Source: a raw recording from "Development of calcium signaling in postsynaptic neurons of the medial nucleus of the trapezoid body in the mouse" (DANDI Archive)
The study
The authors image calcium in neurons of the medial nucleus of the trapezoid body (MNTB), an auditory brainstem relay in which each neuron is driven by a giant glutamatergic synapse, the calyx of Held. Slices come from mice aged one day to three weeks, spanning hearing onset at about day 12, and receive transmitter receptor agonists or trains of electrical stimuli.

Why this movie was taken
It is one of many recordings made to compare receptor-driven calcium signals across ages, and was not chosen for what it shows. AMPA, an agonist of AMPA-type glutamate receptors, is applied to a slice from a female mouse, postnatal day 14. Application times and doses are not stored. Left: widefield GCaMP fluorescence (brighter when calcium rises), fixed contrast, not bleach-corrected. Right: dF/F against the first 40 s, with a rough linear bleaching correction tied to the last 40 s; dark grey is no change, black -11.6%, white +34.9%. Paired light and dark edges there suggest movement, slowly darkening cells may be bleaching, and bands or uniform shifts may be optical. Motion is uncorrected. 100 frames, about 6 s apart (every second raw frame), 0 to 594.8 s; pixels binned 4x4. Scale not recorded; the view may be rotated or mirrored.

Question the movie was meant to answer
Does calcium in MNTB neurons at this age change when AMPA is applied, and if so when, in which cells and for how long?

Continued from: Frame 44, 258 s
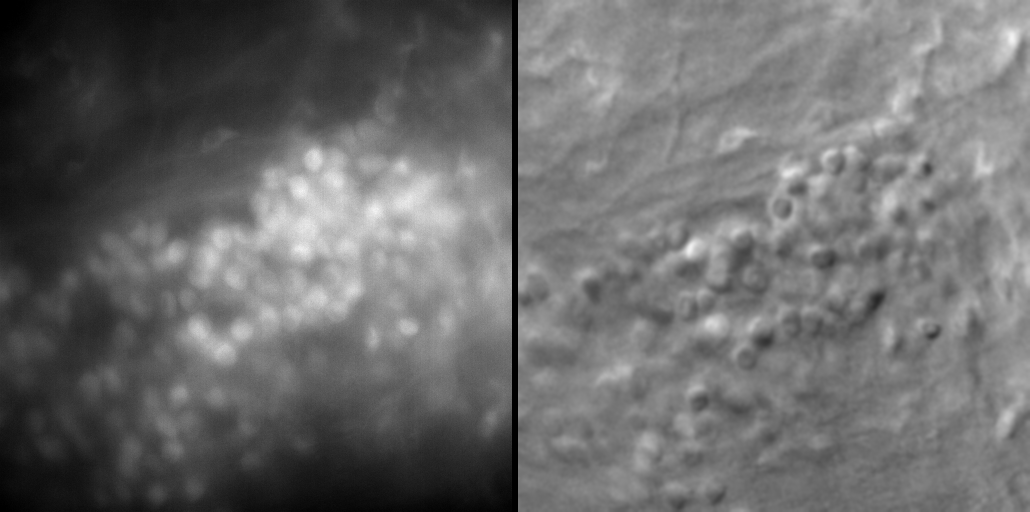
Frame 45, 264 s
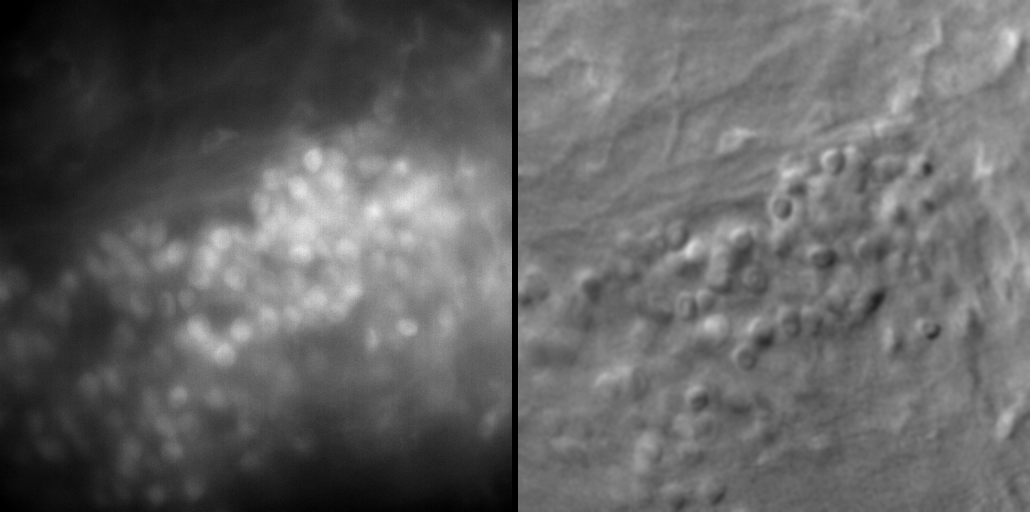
The ebb continues: over these 6 s the loaded MNTB cells lose a little more GCaMP signal while most principal neurons still do not fill. The first loaded cell and the upper-margin patch both fade further, whereas the lower-edge cell stays a compact bright disc. The surrounding haze changes less than these two cells do, so fading background light alone explains their decline less well, although soma edges shift slightly and part of the loss could still be positional.

Calcium entry has probably fallen below the rate of pump and exchanger removal in those two cells, while the lower-edge cell either still admits calcium or clears it more slowly. The strands along and above the band's upper margin remain raised, so recovery is still uneven. The rimmed upper-edge soma keeps its size and dark centre, giving no sign of progressive swelling. Whether AMPA is washing out or its receptors are desensitised cannot be told without the application times.

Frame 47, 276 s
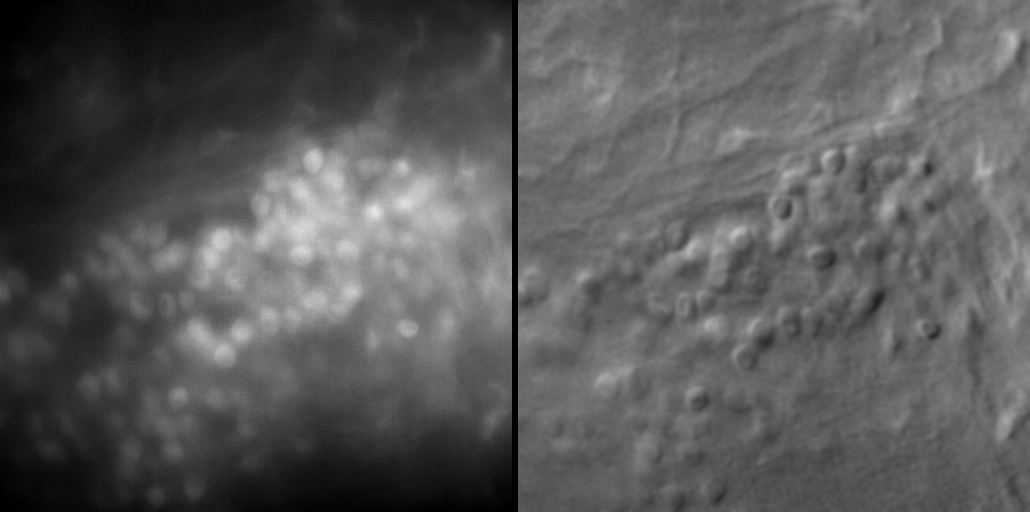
The calcium signal is now clearing from nearly every compartment that responded, including the slower ones. Between 264 and 276 s the lower-edge MNTB cell, which had held its load, shrinks to a fainter spot, and the first loaded cell fades further. Beyond the band's upper edge, the small process-like structure and the strands that outlasted the diffuse signal also lose GCaMP brightness, while staying almost in place. Calcium entry has probably fallen below removal there too, so the lower-edge cell looks like a later or slower version of the others. Because soma edges also soften, a small focus change may add to the loss.

Two places run against the ebb: a soma at the middle of the band's upper margin becomes a more evenly pale disc, and a diffuse patch in the sparse tissue below the band tightens into a compact bright spot. Late calcium entry is possible, but so are cells coming into focus. Most principal neurons still do not fill.

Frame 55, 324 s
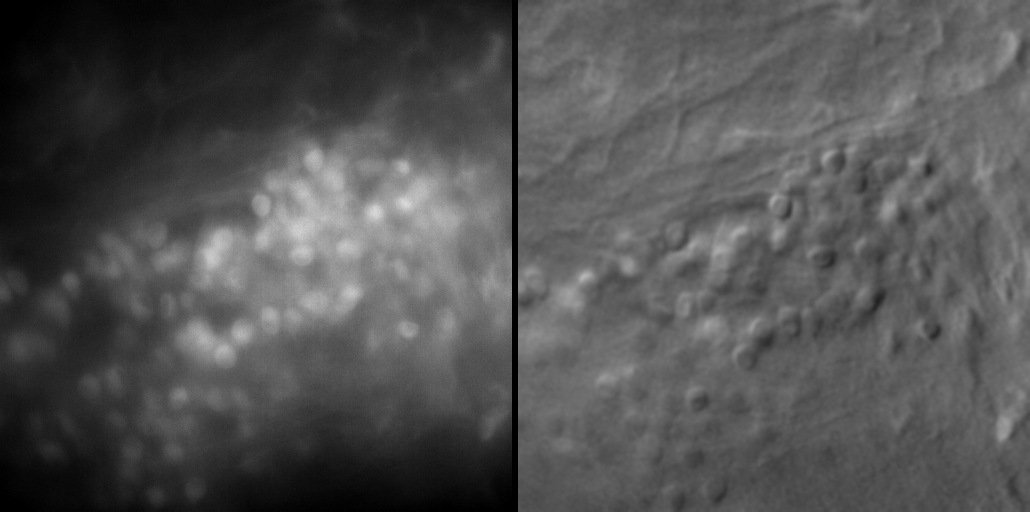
A new, local calcium rise begins at the sparser end of the MNTB band as the shared ebb levels off. From about 288 to 318 s the surrounding signal stops falling, near 5-7% dF/F in the band and about 8% beyond it, so calcium may be settling at a raised level, although the bleaching correction is too rough to be sure. By 294 s one upper-margin soma at the sparser end and a diffuse patch beside it gain GCaMP signal. They are bright by 300-306 s and still raised at 324 s. A neighbouring soma nearer the middle joins by about 318 s, and faint haze spreads below them. The somata barely move, so calcium entry explains this better than displacement.

AMPA may be reaching these cells late, or their potassium currents and buffering may have held out longer. Transmitter released by neighbours or failing calcium control are also possible. The strands and dense end do not brighten again, which makes a second field-wide drug pulse less likely.

The compact spot below the band fades. Most principal neurons do not stand out. At 324 s the rimmed upper-edge soma's centre begins to pale while the tissue is still, which suggests calcium is starting to rise there too.

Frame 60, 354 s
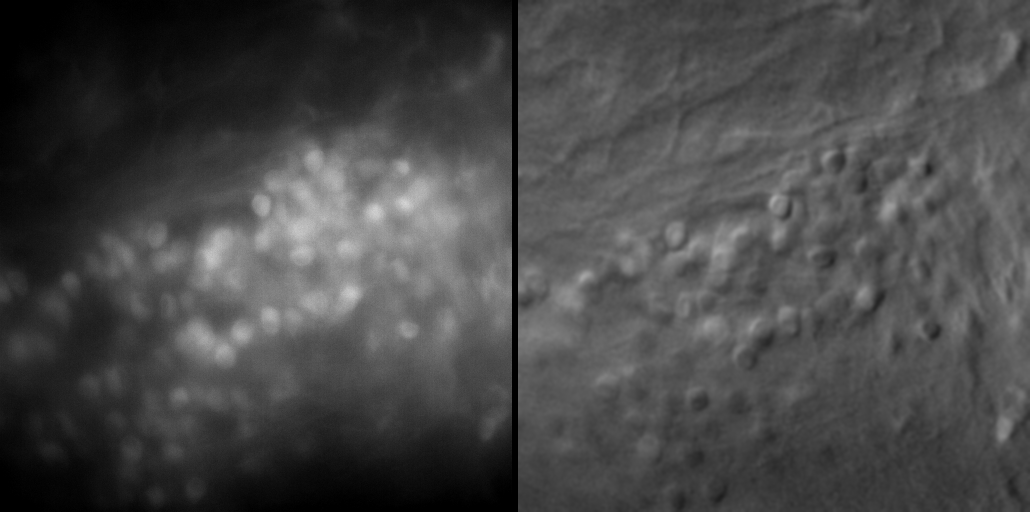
More MNTB principal neurons are taking on calcium, late and one by one, after the early wave around them has ebbed. From 330 to 342 s two separate somata on the band's upper margin, one of them the rimmed cell, turn from dark-centred rings into pale discs. Two lower-edge somata, one midway along and one near the dense end, follow by about 336-348 s. All stay raised to 354 s while the tissue hardly shifts, so calcium entry is the best explanation, and by 354 s another upper-margin soma toward the sparser end is brightening.

Depolarised cells probably cross the threshold for calcium-channel opening at different times, as potassium currents, buffering or drug access vary; failing calcium control is also possible. In the sparser end, the two somata that rose earlier fade along with the nearby patches and haze, suggesting removal is overtaking entry there.

The field-wide darkening at 354 s is strong in cell-poor tissue but hardly touches the band, so it is probably optical. Most somata do not stand out from their surroundings.

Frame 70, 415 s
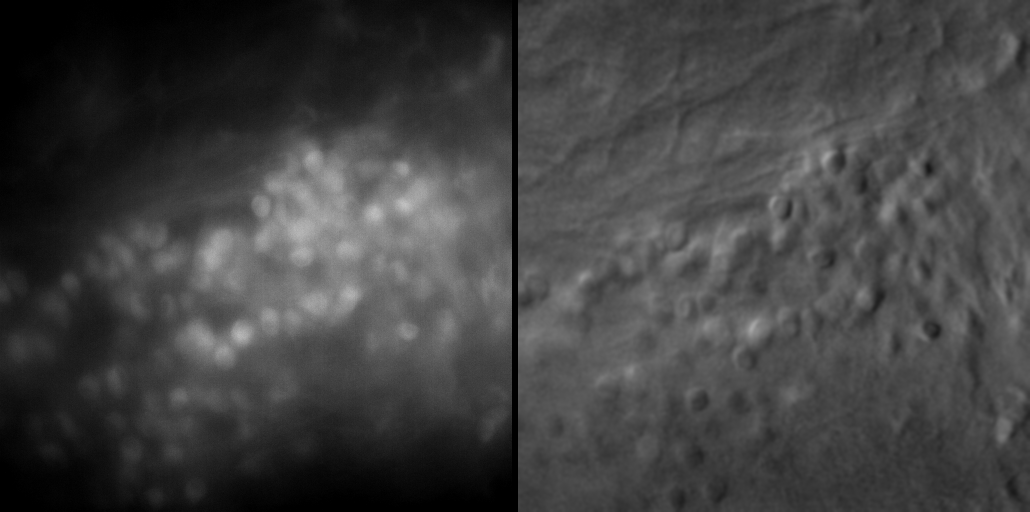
The extra calcium load is passing from cell to cell: the neurons that filled late are clearing while others take over. The two upper-margin somata peak near 336-342 s and then fade gradually. By 415 s the rimmed one again has a dark centre and is no larger, so its load lasted about a minute and was reversible, which argues against failed calcium control there. The two lower-edge somata fade too, as does the upper-margin soma toward the sparser end after peaking near 366 s.

A neighbouring lower-edge cell brightens from about 385 s and is a filled disc by 415 s. At the same time a soft, elongated patch brightens at the upper margin of the dense cluster, peaking near 391-397 s and still raised at 415 s; its shape suggests a process or a cell out of focus. Entry, probably through depolarisation-opened calcium channels, fits both better than movement. Either some AMPA remains or delayed excitation reaches cells one by one.

In the sparse tissue below, a pale disc peaks near 366-373 s and fades, while a small spot strengthens. The 354 s darkening reverses by 360 s and another comes at 415 s, mainly outside the band, supporting an optical cause. Most principal neurons do not stand out.

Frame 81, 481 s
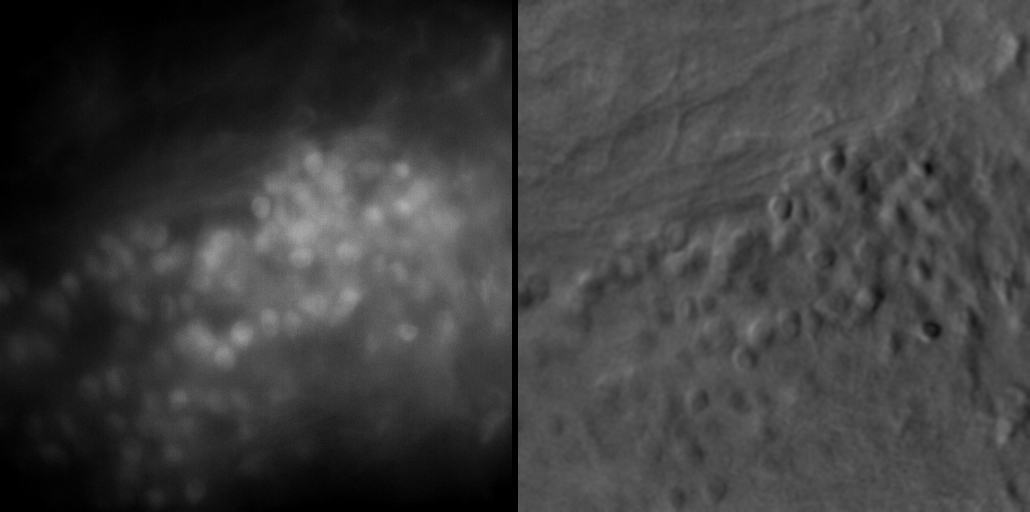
The last loaded MNTB cells are clearing their calcium, and no new cell takes over, so the cell-by-cell sequence appears to be ending. The lower-edge soma that filled from about 385 s stays bright to 427 s, then fades stepwise; by 481 s only a pale edge and faint body remain. The elongated patch at the upper margin of the dense cluster fades in parallel. The somata drift by only about a twentieth of their width, so this is unlikely to be displacement.

In the sparse tissue below, the small spot that had been strengthening also fades, as do a faint oval and a diffuse patch. The isolated transients at 72 and 132 s cleared within about 6-12 s, so a decline lasting tens of seconds probably reflects dwindling entry as depolarisation wanes, or calcium slowly released from mitochondria, rather than slow pumps.

Most somata now look slightly darker than the tissue around them, probably from bleaching, while the field as a whole is still a few per cent above its starting level. Because the correction is tied to the recording's end, full recovery to resting calcium cannot be judged.

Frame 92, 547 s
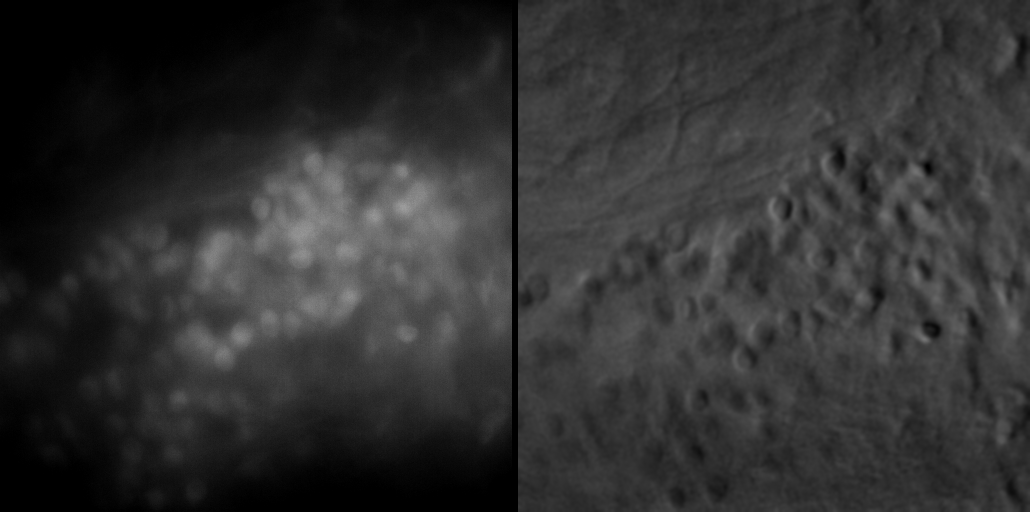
The MNTB neurons have gone quiet again: over these 66 s no soma fills, and the last loaded cell finishes clearing. That lower-edge neuron loses its remaining pale edge by about 493-505 s and then matches its neighbours, so its load was reversible too. The faint patch in the sparse tissue below the band also disappears. Entry has probably stopped, through washout or desensitisation, while pumps and exchangers removed what remained.

Somata at the sparser end and below the band now show as discs darker than the tissue around them. GCaMP bleaching probably explains this better than calcium below rest, though a small undershoot cannot be excluded. The darkening at 547 s affects cell-poor tissue far more than the band, so it is probably optical.

The rimmed upper-edge soma keeps its size and dark centre. The slice drifts slowly and steadily, by about a twentieth of a soma width, which keeps paired edges on the cells. Neither progressive swelling nor a sustained calcium overload is visible.

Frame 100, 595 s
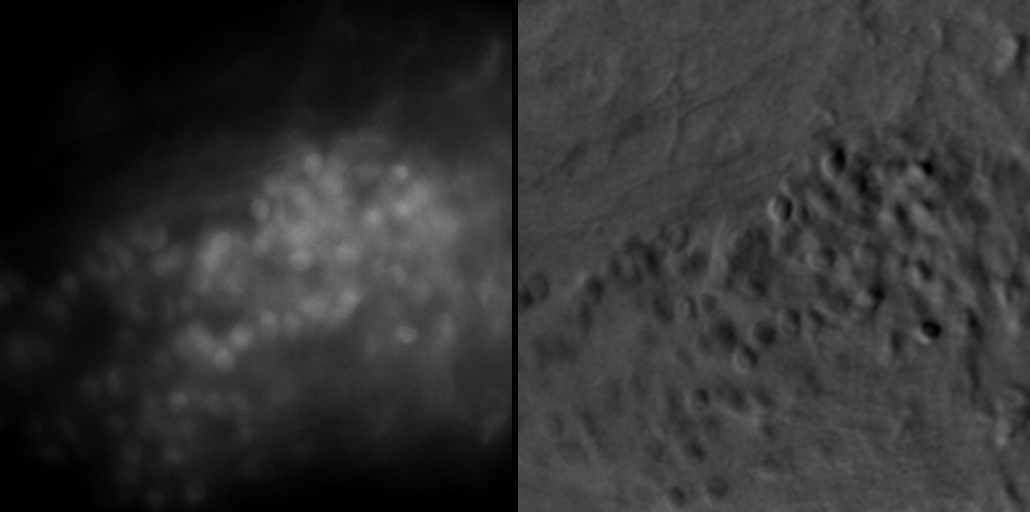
The MNTB neurons stay quiet to the end of the recording: no soma fills between 547 and 595 s, and the cells keep their sizes while the slice drifts slowly on. Several somata, most visibly two neighbours near the band's lower edge, become slightly darker discs while the surrounding tissue returns near baseline. GCaMP bleaching that outpaces the shared correction in bright cell bodies is the likeliest cause. The darkening of cell-poor tissue from 547 s persists, deepest at 571 s, and lifts by 577 s, supporting an optical origin.

Overall, two neurons gave brief isolated transients at 72 and 132 s. From about 150 s calcium rose across the MNTB and the tissue beside it, peaked at 234-240 s and ebbed by about 288 s, while scattered somata took on extra loads at different times, most clearing over tens of seconds to a minute or more. Most principal neurons rose no more than the tissue around them. That fits strong low-voltage-activated potassium currents [PMC7887315], receptor desensitisation and buffering, but blurred light could hide modest somatic rises. Without application times, AMPA as the trigger remains an inference.

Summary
MNTB principal neurons are normally driven by the calyx of Held through fast, largely calcium-permeable AMPA receptors [PMC6961283]. Bath AMPA bypasses the calyx: it can depolarise the cell, open calcium channels and admit calcium directly, while low-voltage-activated potassium currents [PMC7887315], desensitisation, buffering and extrusion limit the load. The population was quiet at first, apart from one neuron's brief transient at 72 s and another's at 132 s, each gone within about 6-12 s.

From 144-150 s, and clearly by 162 s, GCaMP rose across the band and the tissue beside it. It climbed fast to about 174 s, then more slowly to a peak of about 19% dF/F in the band and 21% beside it at 234-240 s, fell to about 6-8% by 288 s and declined slowly after that. On top of this shared rise, single somata loaded: one in the band's middle from about 186 s for over a minute, a lower-edge soma briefly at 198 s, and a few others from about 210 s. More followed one by one: at the sparser end from about 294 s, along both margins at 330-348 s, and at the lower edge and the dense cluster's upper margin from about 385 s. Each cleared, the last by about 505 s. Most principal neurons never stood out from the tissue around them. Slow creep of the tissue during the response, abrupt slips at 114 and 240 s, focus changes and bleaching obscured small responses.

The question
Calcium did change. A shared rise began at about 150 s, peaked at 234-240 s and had mostly ebbed by 288 s, in the band as well as beside it; after 174 s the band gained more light in absolute terms than its surroundings, so its signal was not just stray light from them. A scattered minority of somata carried extra loads between about 186 and 450 s, mostly for tens of seconds to over a minute each; 204, 234, 324, 342 and 415 s show this best. By 547-595 s no soma remained raised.

Application times are not stored, so latency cannot be measured and AMPA cannot be proved the cause. The timing supports it: two other P14 slices given AMPA, and an NMDA recording from this same animal, also began their main rise at about 160-190 s after a quiet start, as a common application schedule would produce. None is a drug-free control.

In one of those AMPA slices most somata did brighten visibly beyond the tissue around them, so such filling can be resolved by this kind of recording. Here about 7% of somata exceeded their surroundings by more than 3% dF/F at 234 s. The others may have shared in the common rise, since blurred light from out-of-focus cells and processes hides modest somatic changes.

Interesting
1. Tissue beside the MNTB rose about twice as steeply as the band in dF/F at first (15% against 7% at 162 s), yet both began together and the absolute gains were similar. Neighbouring neurites or glia may respond more strongly, or their dim baseline may exaggerate the difference. The timing is fairly secure, the source unknown. Cell-type-specific GCaMP with confocal or two-photon imaging and local AMPA puffs would test this.

2. Somata took on extra calcium at different times, some after the shared signal had ebbed. This could reflect differing potassium currents, buffering or drug access, or secondary transmitter release. Staggering is secure after allowing for movement; the cause is a guess. Tracking a co-applied dye, blocking spikes with TTX or potassium channels with dendrotoxin, and patching early and late cells would help separate these.

3. Single neurons cleared their calcium within about 6-12 s before the shared rise, but most loads during and after it lasted tens of seconds or more. Prolonged entry is a likelier cause than slow pumps, since clearance can be fast in this slice, though the comparison is between different cells. Faster imaging with a calcium-channel or receptor blocker added mid-load would test it.

4. The rimmed upper-edge soma filled by about 330-342 s, then regained its dark centre by 415 s without visible enlargement. Calcium may have reached the nuclear region, or out-of-focus cytoplasm may have masked it. Confidence is low; nucleus-targeted GCaMP with optical sectioning would decide.

